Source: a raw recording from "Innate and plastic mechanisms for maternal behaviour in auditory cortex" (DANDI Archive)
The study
Virgin female mice can learn to retrieve isolated pups while co-housed with a mother and litter. The authors imaged calcium in excitatory or inhibitory neurons of female auditory cortex during pure tones, pup calls and calls morphed in tempo, to ask how much sensitivity to pup calls is innate and how experience and oxytocin shape it.

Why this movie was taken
It is one of many recordings in the collection, and was not chosen for what it shows. It is in vivo two-photon imaging of excitatory neurons in a C57BL/6 female; pup experience is not described (the file's own text says both EV62 and NV62). Trains of 22 kHz tones at several repetition rates were played; the session label suggests 100 ms pips. Sound times are not stored, so no change can be tied to a sound. Single grey panel: a cell brightens as calcium rises with firing; the indicator is not named. Raw frames 1126-1359 of 1620, about 3.9 frames per second, 0 to 59.14 s, shown as a 3-frame running mean (0.8 s), lightly smoothed, fixed contrast, gamma 0.7, enlarged 1.5-fold. No motion or bleaching correction; scale unknown; the picture may be rotated or mirrored.

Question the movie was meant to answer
Do excitatory neurons in this field change brightness while tone trains at different repetition rates are played, and if so which cells, when and for how long?

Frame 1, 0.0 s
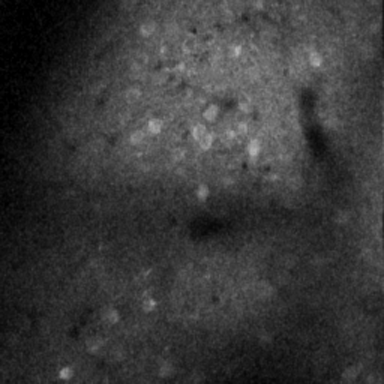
These are excitatory neurons in the auditory cortex of a living female mouse, probably in the upper layers, embedded in a felt of dendrites and axons called neuropil. Sound reaches them from the cochlea through the brainstem and thalamus, and then through local cortical connections. When a neuron spikes, voltage-gated channels admit calcium, the indicator brightens within a fraction of a second, and the signal fades more slowly as calcium is pumped out. In other recordings, suppression already present in the thalamus, plus cortical inhibition and proposed synaptic depression, limits how well cortical neurons follow closely spaced sounds (PMC7390390), so trains of 22 kHz tones at different rates test each cell's preferred tempo, a feature that also matters for pup calls.

At this moment a few dozen cell bodies stand out from the glowing neuropil, most of them in the densely labelled region above the broad dark band. Several, including a touching pair near its middle, appear as rings with dim centres, as expected if the indicator fills the cytoplasm but is kept out of the nucleus. The elongated dark channel beside this group is probably a blood vessel, and the dark band may be the shadow of a shallower one. The brightest cells could be firing or simply hold more indicator; one frame gives a baseline, not a response.

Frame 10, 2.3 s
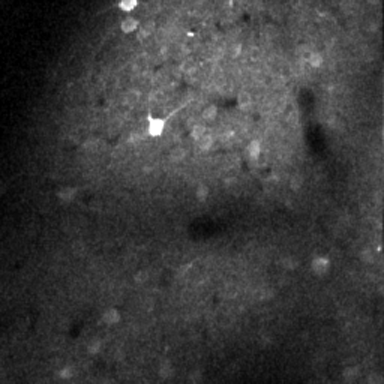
One excitatory neuron, left of the touching pair, fires strongly, probably in a burst of spikes, while those neighbours hardly change. Its soma brightens by 0.5 s and reaches the display limit by about 0.8 s, so any later rise or fall there is hidden. Its dendrites light up too, reaching furthest at about 1.0 s. Spikes probably travel back into them and open calcium channels along the way. By 2.3 s only the stretches near the soma remain clear, consistent with thin branches clearing calcium faster because they have more membrane per volume, although a small focus shift could contribute.

Other cells keep their own schedules. A cell below the dark band starts rising with the first neuron, by about 0.5 s, but climbs gradually and is brightest near 2.3 s. Two somata at the upper edge stay dim until about 1.3 s and then rise to 2.0 s, the outer one more strongly. This sparse, staggered activity argues against one synchronous volley, but could be sound-driven or spontaneous. Two lower-left cells dim, either through calcium decay or slight focus change.

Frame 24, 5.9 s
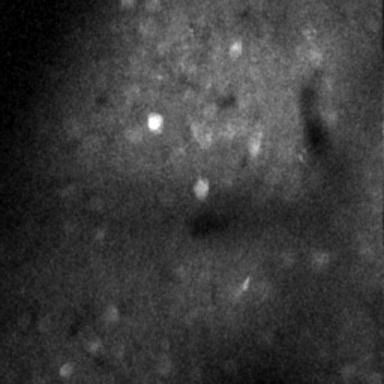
The strongly active neuron stays loaded with calcium while others take brief turns. Its soma remains at or near the display limit through 5.9 s; only its rim slips below it from about 5.1 s, while the tissue is moving, so continued spiking cannot be told from slow clearance. Its dendrites reappear more widely at 2.8 s, either with renewed spiking or a slight focus change, then largely vanish by 3.6 s, while calcium probably lingers longer in the bulkier soma.

At the upper edge, the outer cell fades as its neighbour toward the vessel lights up at 2.8 s, peaks near 3.1 s and is dim by 5.4 s. A far-left soma level with the dark band also fires, peaking at 2.8 s with a process on its outer side. Another cell in the upper group peaks near 5.4 s, as does a short process, probably dendritic, below the dark band. The cell below the band seen earlier fades unevenly.

The tissue shifts at 4.6 and 5.9 s. The cell just above the band brightens in steps at those moments, but stays well above its earlier level in between, so it probably fires while movement exaggerates the steps. The staggered activity still shows no common volley, and cannot be assigned to tones.

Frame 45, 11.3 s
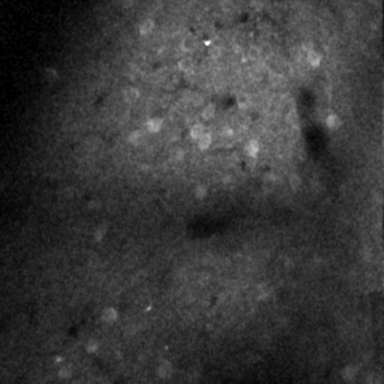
The strongly active neuron now recovers, probably because its burst has ended and calcium is being cleared. Its soma is still at the display limit at 6.1–6.7 s. It then falls fastest to 8.7 s and more gradually to 11.3 s, ending near the level of the touching pair. The active upper cell also fades by about 9.5 s.

The cell just above the band is brightest near 6.1 s and then dims steadily through 11.3 s. Neighbouring nuclei are already sharp by 7.7 s, so this long decline is more probably calcium clearance than focus. A ring-shaped soma below the band, not visible before, lights up at 6.7–7.4 s and fades by about 9 s, a brief turn of its own.

Small processes, probably dendrites of cells outside this plane, take separate turns: one in the upper group at 6.7 s, one at lower left at 7.7–8.7 s, and another near the top from 9.5 s. Local dendritic calcium or back-propagating spikes could produce these. Across the vessel, a soma brightens by 10.5 s and peaks near 11.0 s. Activity thus remains staggered, with no visible shared volley.

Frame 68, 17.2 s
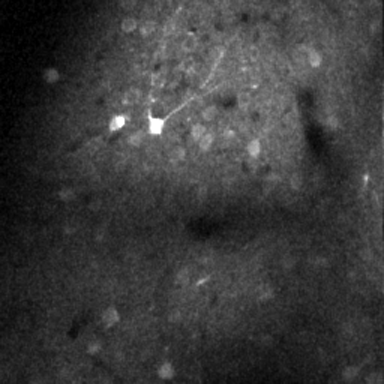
The strongly active neuron fires a second burst, and this time an excitatory neighbour fires with it. After the first cell has rested from 12.3 to 16.1 s, its soma jumps to the display limit by 17.2 s and two dendrites light up, again suggesting spikes that invade the branches. The neighbour is slightly ahead: it flickers at about 14.1 and 15.6 s, climbs again from 16.4 s, and is already bright at 16.6 s when the strongly active soma has barely moved. The touching pair stays flat. Shared input could recruit both cells, as could a connection between them, but one coincidence cannot separate these from chance. A spot along the dendritic path glows at 14.3–15.1 s, before the burst. It could be local synaptic calcium, or merely a crossing axon.

Other cells take separate turns. The soma at the lower edge bursts strongly between 12.0 and 13.1 s with thin dendrites, then decays slowly after they fade. A cell below the band lights more weakly, with its own dendrites, near 12 s. A far-left upper soma peaks near 13.1 s and is dimmer by 17.2 s, the inner of the two upper-edge somata brightens again near 15.6 s, and the soma across the vessel fades unevenly. A short process below the dark band, separate from the one lit at 5.4 s, brightens by 16.1 s. The tone trains still cannot be matched to any of this.

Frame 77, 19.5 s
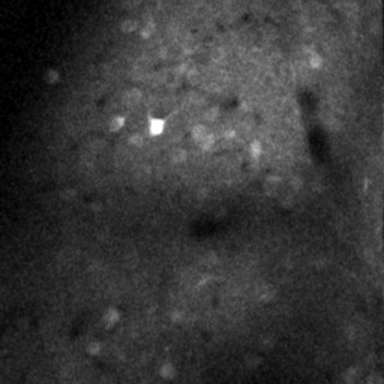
The paired burst now unwinds, with the two excitatory neurons separating. The strongly active cell's dendrites reach their fullest at 17.4 s, when both main branches are lit far from the soma. The outer stretches fade by 17.9 s, and little more than stubs remain by 19.5 s. Its soma stays at the display limit throughout, so continued spiking cannot be told from slow clearance of a large calcium load. The neighbour holds its brightness until about 17.4 s and then declines steadily, leaving a dim body with a brighter edge. It probably fired fewer spikes or stopped sooner, so a near-shared onset, with the neighbour slightly ahead, did not become a shared duration.

The tissue changes focus around 18.4 s, when the touching pair shows sharp nuclei, and blurs again by 19.5 s. This probably exaggerates the dendritic loss, although the retreat had already begun. The pair shows no clear response, and the short process below the band fades. No new soma clearly joins.

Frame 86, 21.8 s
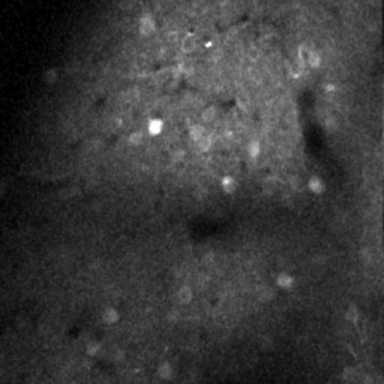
A new excitatory neuron fires beside the lower end of the vessel, while the second burst of the strongly active cell outlasts its partner's. The new soma lights up by 20.0 s, and thin dendrites running along the vessel and toward the elongated cell are clearest at 20.5 s. They have mostly faded by 21.5 s while the soma stays bright, again as if spikes invaded the branches and the soma cleared calcium more slowly. The earlier burst partner is already faint by 20.0 s; the strongly active soma still sits near the display limit.

From 21.0 s many processes, rings and a tiny intense spot, probably a dendrite crossing the plane, appear together. Nuclei sharpen at the same moment, so tissue movement probably reveals much of this; a common volley is not needed. Two somata stand apart from it. One at the dark band's upper margin climbs steeply from 21.2 to 21.8 s, and one below the band roughly doubles its brightness from 20.5 to 21.5 s. Both were dim in earlier frames of similar sharpness and the touching pair hardly changes, so these two are probably firing. None of this can be tied to a tone.

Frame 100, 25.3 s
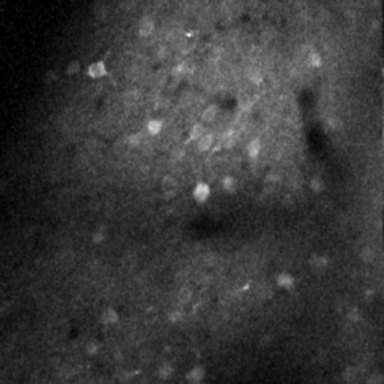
Activity passes to two excitatory neurons that were dim moments before, as the strongly active cell's second burst finally winds down. One, at the upper left and hardly visible until now, lights up between 24.1 and 24.8 s with its dendrites and a dim nucleus. The other, the cell just above the dark band last active near 6 s, is faint at 24.1 s and climbs through 25.3 s, suggesting spikes that keep adding calcium. Focus shifts around 24.8 s, when the touching pair's nuclei sharpen, but is unlikely to explain two such large rises while nearby somata change little. Their near-coincidence could reflect shared input or chance.

The soma at the band's upper margin adds a second, larger rise that peaks at 23.6 s, when a dendrite running from it is clearest; then both fade. The soma below the band peaks again about half a second later. In the upper group a crescent-shaped structure shines from 22.3 to 24.1 s, and a soma at the upper left, near the one that fires later, is lit from 22.3 to 24.6 s. The strongly active soma falls steadily from about 23.5 s, and the cell by the vessel's lower end also dims.

Oblique processes beside the touching pair and the short process below the band brighten by 25.3 s, perhaps dendritic calcium, perhaps focus. Turn-taking continues without a shared volley.

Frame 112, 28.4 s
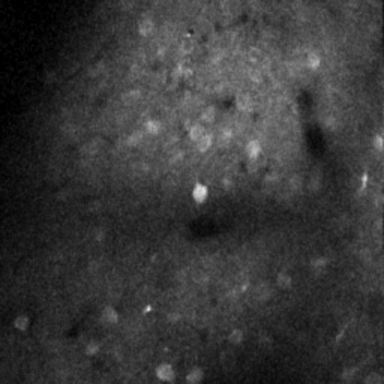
The two excitatory neurons that lit up together now part ways, so their near-shared onset again fails to become a shared duration. The upper-left cell falls by half in about a second and is almost lost by 27.4 s, probably because a brief burst left little calcium to clear. Two faint somata near it vanish as well; both had been active earlier and were already declining, so calcium clearance accounts for this without a change of focus. The cell just above the dark band peaks near 25.9 s, dips by about 27.4 s, then recovers by 28.4 s, with a thin process rising from its soma, suggesting renewed spiking. The strongly active cell sinks close to its neighbours' level.

Others take turns. A far-left lower soma appears at 26.9 s, peaks around 27.4 s and fades. Across the vessel, a process brightens from 26.9 s and a soma above it from 27.9 s, while the lower-edge cell also rises. The processes beside the touching pair and below the band peak near 25.9–26.4 s and fade; another at lower left lasts longer. The pair stays flat, and no shared volley appears.

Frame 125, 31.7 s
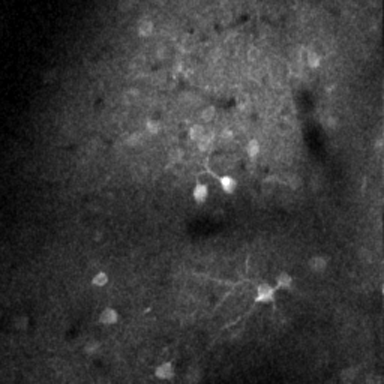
Excitatory neurons on both sides of the dark band start brightening within about half a second, at 30.2–30.7 s, the closest approach yet to a shared event. The soma just above the band fades until 30.2 s, then rebounds by 30.7 s. Its neighbour toward the vessel, the margin soma that fired at 21.2–24 s, rises with it from faint and nears the display limit by 31.7 s. The neighbour's forked dendrite follows, clearest at 31.7 s, consistent with spikes invading the branches. One branch approaches the first soma, but overlap does not show a synapse.

Below the band, one soma rises at 30.2 s and peaks near 30.7 s; the adjoining cell then brightens steadily, its dendritic arbor spreading wide by 31.2 s. A lower-left ring also climbs from 30.2 s. Focus may sharpen thin processes, but hardly explains such large, cell-specific rises.

The onsets are close, but the peaks spread over more than a second. Common input, perhaps a tone train or a spontaneous active state, could recruit this subset; with so many cells taking turns, chance is not excluded. The touching pair stays nearly flat, and the soma and process across the vessel fade, so the field as a whole does not fire together.

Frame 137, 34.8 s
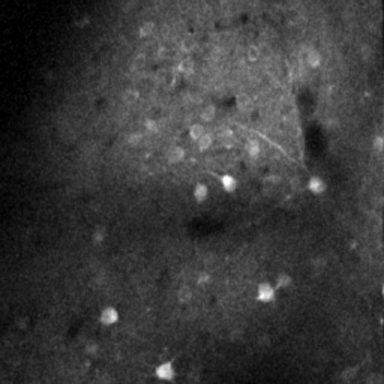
The excitatory neuron at the vessel's lower end fires again, about 14 s after its first burst. Its soma lights up by 34.3 s and is brighter by 34.8 s, and the same two dendrites reappear, one along the vessel and one toward the elongated cell, supporting spikes that invade the branches. Processes at the vessel's upper end glow at 33.8 s, slightly earlier. They could be distal branches receiving input or belong to another cell.

Recruitment below the band also spreads: the lower of the two lower-left somata jumps near the display limit by 32.3 s and declines from about 33 s, while the cell at the lower edge brightens and stays bright. The ring above that lower-left soma fades meanwhile. The wide arbor dims from 32.8 s and is nearly lost by 34.3 s while its soma remains bright, probably because thin branches clear calcium faster.

Above the band, the forked dendrite shrinks, but its soma stays near the limit. The closely timed onsets near 30.5 s thus unfold into a staggered sequence rather than a lasting volley.

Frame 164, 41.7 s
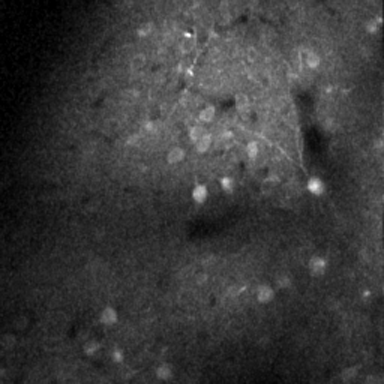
The excitatory cells below the dark band shut down over several seconds while a new set takes over. The lower-edge soma holds near the display limit until 35.8 s, then fades; the lower-left soma and the cell that had the wide arbor were already declining, probably as calcium is pumped out after their bursts.

At 35.1–35.6 s, as the vessel-end soma peaks, fine branches light up around the elongated cell and at the vessel's upper end, crossing in several directions, so dendrites of more than one neuron are probably active. A second cluster follows near 38 s. The forked-dendrite cell, its partner and the vessel-end neuron all turn upward between about 37.6 and 38.1 s, and the soma that led the 30 s event below the band rises slightly earlier, while the touching pair stays flat. This favours shared input over focus, though chance remains possible. The partner is brightest around 35.8 and 38.4 s, each time with a thin process rising from it. The vessel-end neuron is brightest at 41.7 s, with both dendrites visible.

A soma far across the vessel fires from 36.4 s, peaks near 37.4 s and then fades. By 40.5–41.7 s, a different soma below the band and a small lower-left one brighten. A beaded process with two intense spots in the upper group lights up too, either dendrite or axon.

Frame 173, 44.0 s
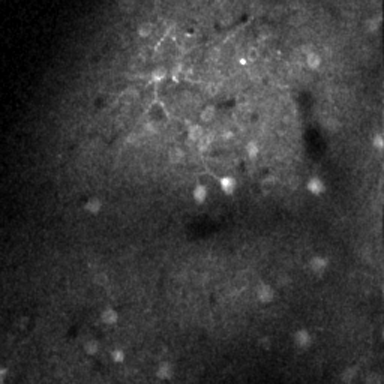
A widely branched dendritic arbor lights up in the upper group, and the excitatory neuron with the forked dendrite fires again. The arbor emerges at 43.0–43.3 s and is fullest near 43.8 s, with branches meeting at an intense node. It may be the tuft of a deeper neuron carrying back-propagating spikes or a dendritic calcium spike. The touching pair blurs by 44.0 s, so a focus shift may affect how much of it shows, but the branches were already brightening while the pair was sharp. A nearby compact spot, possibly a dendrite in cross-section, rises in parallel.

The forked-dendrite soma declines until 43.5 s, then reaches the display limit by 44.0 s with its fork relit. Its bright partner had peaked near 42.2 s and does not rise with it. Next to the touching pair, a soma on the side away from the band brightens by about a fifth at 42.2 s and fades, while the pair stays flat. Elsewhere, a left-side soma near the dark band's level, not the one lit at 2.8 s, appears by 42.5 s, peaks near 43.0 s and fades; a lower-right soma and one across the vessel also brighten. The vessel-end neuron's dendrites vanish by 42.5 s though its soma stays bright. Recruitment is clustered but staggered, with no assignable tone.

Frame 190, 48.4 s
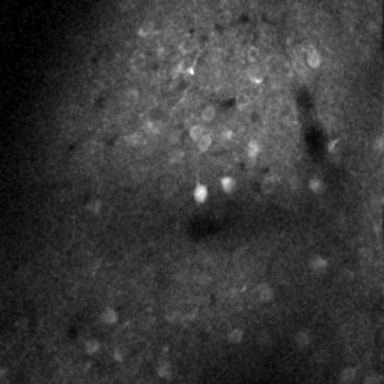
The partner of the forked-dendrite neuron now fires its strongest visible burst so far, about 1 s after that neighbour. Its soma starts upward near 44.5 s and reaches the display limit by 45.3–45.6 s as long oblique dendrites light up past the touching pair. The branches fade by 46.9 s while the soma stays bright to 48.4 s, consistent with spikes invading dendrites that clear calcium faster. These branches probably include the oblique processes seen around 25.9 s, when this soma also peaked, so calcium rather than focus alone likely explained them. The forked-dendrite cell holds high to about 45.3 s and then declines, its fork shrinking to a stub.

Other cells join this episode: the small lower-left soma peaks near 44.5 s and the soma below the band near 45.1 s, then both dim. In the upper group, the crescent-shaped structure that shone at 22.3–24.1 s flares again by 45.1 s with its own process, as do thin processes beside the vessel, suggesting brief shared recruitment. The wide arbor is largely gone by 44.8 s, and its neighbouring compact spot fades more slowly. The vessel-end soma dims. By 48.4 s, a spot where the arbor was and a process across the vessel appear, perhaps partly through focus. The touching pair still shows no clear response.

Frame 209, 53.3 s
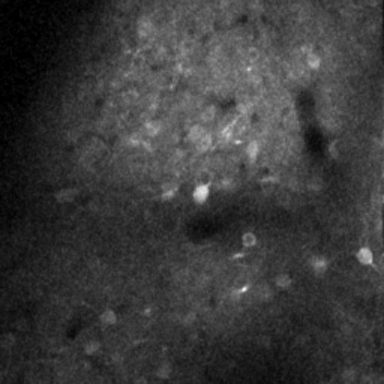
After a lull, a scattered subset of excitatory neurons is recruited, another clustered episode like the one near 30–31 s but more drawn out. Through 51.5 s the earlier active cells wind down: the forked-dendrite neuron, its partner and the vessel-end neuron all dim, probably as calcium is pumped out. The process across the vessel and a soma at the band's upper margin, on the far side of the partner from the vessel, both peak at about 49.2 s and then fade.

The partner is first to turn, rising gradually from 51.7 s and steeply from 53.0 s, with a process from its soma, so spiking has probably resumed. By 52.2 s intense spots glow beside the touching pair, and by 52.5 s a short process lights up below the dark band. From about 52.7 s the ring-shaped soma below the band brightens for the first time since about 7 s, a previously dim soma at the far side rises and by 53.3 s shines with its processes, and the soma below the band between them climbs again. The touching pair blurs at 53.3 s, so a focus shift may help reveal the ring and thin branches. It less easily explains the partner's rise. Shared input is plausible, but the forked-dendrite cell stays low, and no tone can be assigned.

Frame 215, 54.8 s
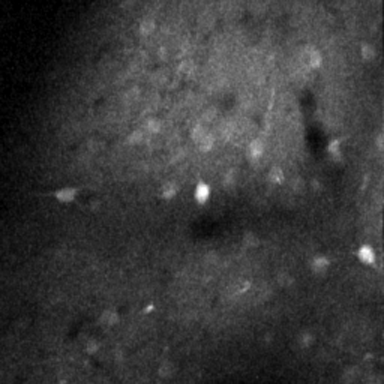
The clustered episode widens rather than ending: more excitatory neurons join over about a second, each on its own schedule. The partner soma stays at or near the display limit while its oblique dendrites extend past the touching pair by 53.5–53.8 s and fade by 54.3 s, again as if spikes invaded branches that clear calcium faster. The far-side soma climbs to the limit by about 54.0 s, with thin processes beside it. The far-left soma level with the band, the one that fired at 2.8 s, fires again more strongly and shows the same process on its outer side; the left-side soma lit at 43 s is a different cell and stays quiet.

A second wave follows. From 54.0 s a beaded process leading to the elongated cell, a long thin process beside the vessel and a compact spot near the band brighten together, while a soma across the vessel rises through 54.5 s. Most of the processes fade by 54.8 s.

The ring below the band holds until about 54.3 s, then nearly vanishes in half a second as the field blurs. Focus explains that better than calcium clearance. Shared input remains plausible.

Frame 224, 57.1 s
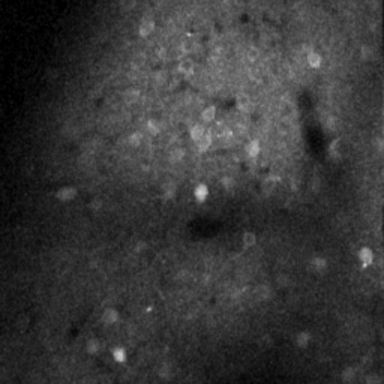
The clustered episode now winds down, while the small lower-left excitatory neuron fires after most other cells have turned quiet. It was active near 41 and 44.5 s, is not evident at 56.3 s, and is bright by 56.8 s and brighter by 57.1 s, too abrupt and local for the focus change to explain easily. The partner soma gets a further push near 55.0 s, then dims with the far-side soma from about 55.3 s, and the far-left soma fades after 55.8 s, probably because spiking has stopped and calcium is being pumped out. The far-side cell keeps a small intense spot at its edge, perhaps the base of a process. A lower-right soma takes a late turn, rising from 54.8 s and peaking near 55.5 s.

The ring-shaped soma below the band returns by 55.3 s as the field sharpens, supporting focus as the cause of its disappearance. It peaks around 55.8 s, then fades while the touching pair stays sharp, so this later decline is more probably calcium clearance.

Intense spots beside the pair reappear from 56.3 s as rings sharpen; focus may simply reveal them. The soma next to the pair that had brightened at 42.2 s rises slightly near 56.6 s. The pair itself shows no clear response.

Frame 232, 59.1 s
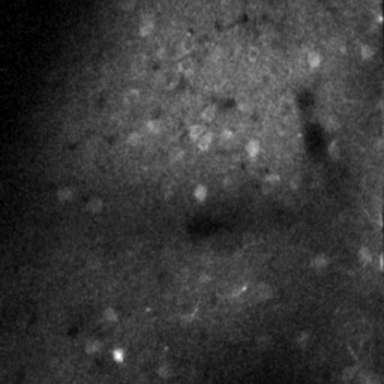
The small lower-left excitatory neuron holds a high calcium level nearly to the end, while the cells of the earlier clustered episode finish recovering. Its soma keeps rising to the display limit at 57.9 s, is brightest near 58.6 s, and begins to fall in the last half second, so spiking probably continued until shortly before then. The partner soma dims steadily, as do the far-side and far-left somata, which fits calcium being pumped out after their bursts. The far-side cell also loses its intense edge spot.

Meanwhile a short process below the dark band brightens again from 57.9 s, where one had glowed at 5.4, 25.9 and 53.3 s, and a second one beyond it appears by 58.9 s, probably dendrites of cells outside this plane. Across the vessel, a soma brightens by 58.1 s, then thin processes emerge. The focal plane drifts over these seconds, because a small dark vessel segment appears near the top and the touching pair's nuclei sharpen, so some of these structures may only be newly revealed.

Throughout these 59 s, activity came in sparse, staggered and sometimes clustered turns, never as a field-wide volley, and the touching pair showed no clear response. Tone tuning cannot be judged without sound times.

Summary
These auditory cortex excitatory neurons receive sound through the thalamus and local circuits. Spikes admit calcium, which brightens the indicator and is then cleared over seconds. Over 59 s, calcium rose in sparse turns. The strongly active cell reached the display limit at 0.8 s, held near it to about 6.7 s, and rested from 12.3 to 16.1 s. It burst again by 17.2 s together with a neighbour that started slightly earlier; the neighbour faded by about 20 s while the active cell stayed bright to about 24 s. The vessel-end neuron fired at 20.0 and 34.3 s. The forked-dendrite cell fired at 21.2–23.6, 30.5 and 44.0 s, and its partner near 6 s, then repeatedly from 25 s, most strongly at 45.6 and 54 s. A small lower-left soma fired near 41, 44.5 and 57 s. Clusters of cells on both sides of the dark band began rising near 30.5, 38 and 52–54 s. Dendrites often faded before their somata, probably because thin branches clear calcium faster; in mouse visual cortex, too, calcium signals rise and decay more slowly in the soma than in dendrites (PMC6974354). The touching pair showed no clear response, and no field-wide volley appeared. Focus shifts make some fine processes uncertain.

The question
The movie answers this partly. Individual excitatory neurons clearly change brightness during the session. The strongly active cell is brilliant at 17.2 s but near its neighbours' level at 31.7 s. The forked-dendrite cell and the wide-arbor cell below the band stand out at 31.7 s, the partner is brightest of its pair at 48.4 s, and the lower-left soma shines at 59.1 s. Most isolated somatic events lose half their peak signal in roughly 1–4 s, and some dendrites last about a second, although slow clearance and the display limit hide when spiking stops. The tightest cluster, near 30.5 s, had seven of about 40 followed structures starting within a second, only borderline more than randomly shifted timing would give. Whether tone trains caused any event, and whether repetition rate mattered, cannot be judged without sound times.

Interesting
1. The strongly active neuron stayed at or near the display limit for about 6 s per episode (from 0.8 and 17.2 s), and needed about 7 s to lose half its signal. This could be sustained drive, intrinsic bursting, or slow clearance in a cell with excess indicator. In another recording of the same field, with 11 kHz trains, one of its events dropped noticeably within about 3 s, which makes slow clearance alone less likely. I am confident of the duration, not the cause. Targeted electrical recording during imaging, with sound timing, would test it.

2. A wide arbor lit up at 43.0–44.0 s without an identified soma and had largely gone by 44.8 s. It may be the tuft of a deeper neuron carrying back-propagating spikes or a dendritic calcium spike. In layer 5 cells of mouse visual cortex, tuft calcium events are widespread and almost always accompanied by somatic ones (PMC6974354), so an active soma outside this plane is likely. Confidence is low because focus shifted. Simultaneous imaging at several depths, with a structural marker to trace the arbor, would test it.

3. The forked-dendrite cell and its partner rose together near 30.5 and 38 s and about 1 s apart at 44–45 s, but only the forked-dendrite cell fired at 21–24 s and only the partner rebounded at 53.3 s. Over the whole movie their rises coincide no more than shifted timing predicts, so shared input is a guess and confidence is low. Longer motion-corrected recordings could measure their correlation, and paired recording or single-cell photostimulation could test for a connection.

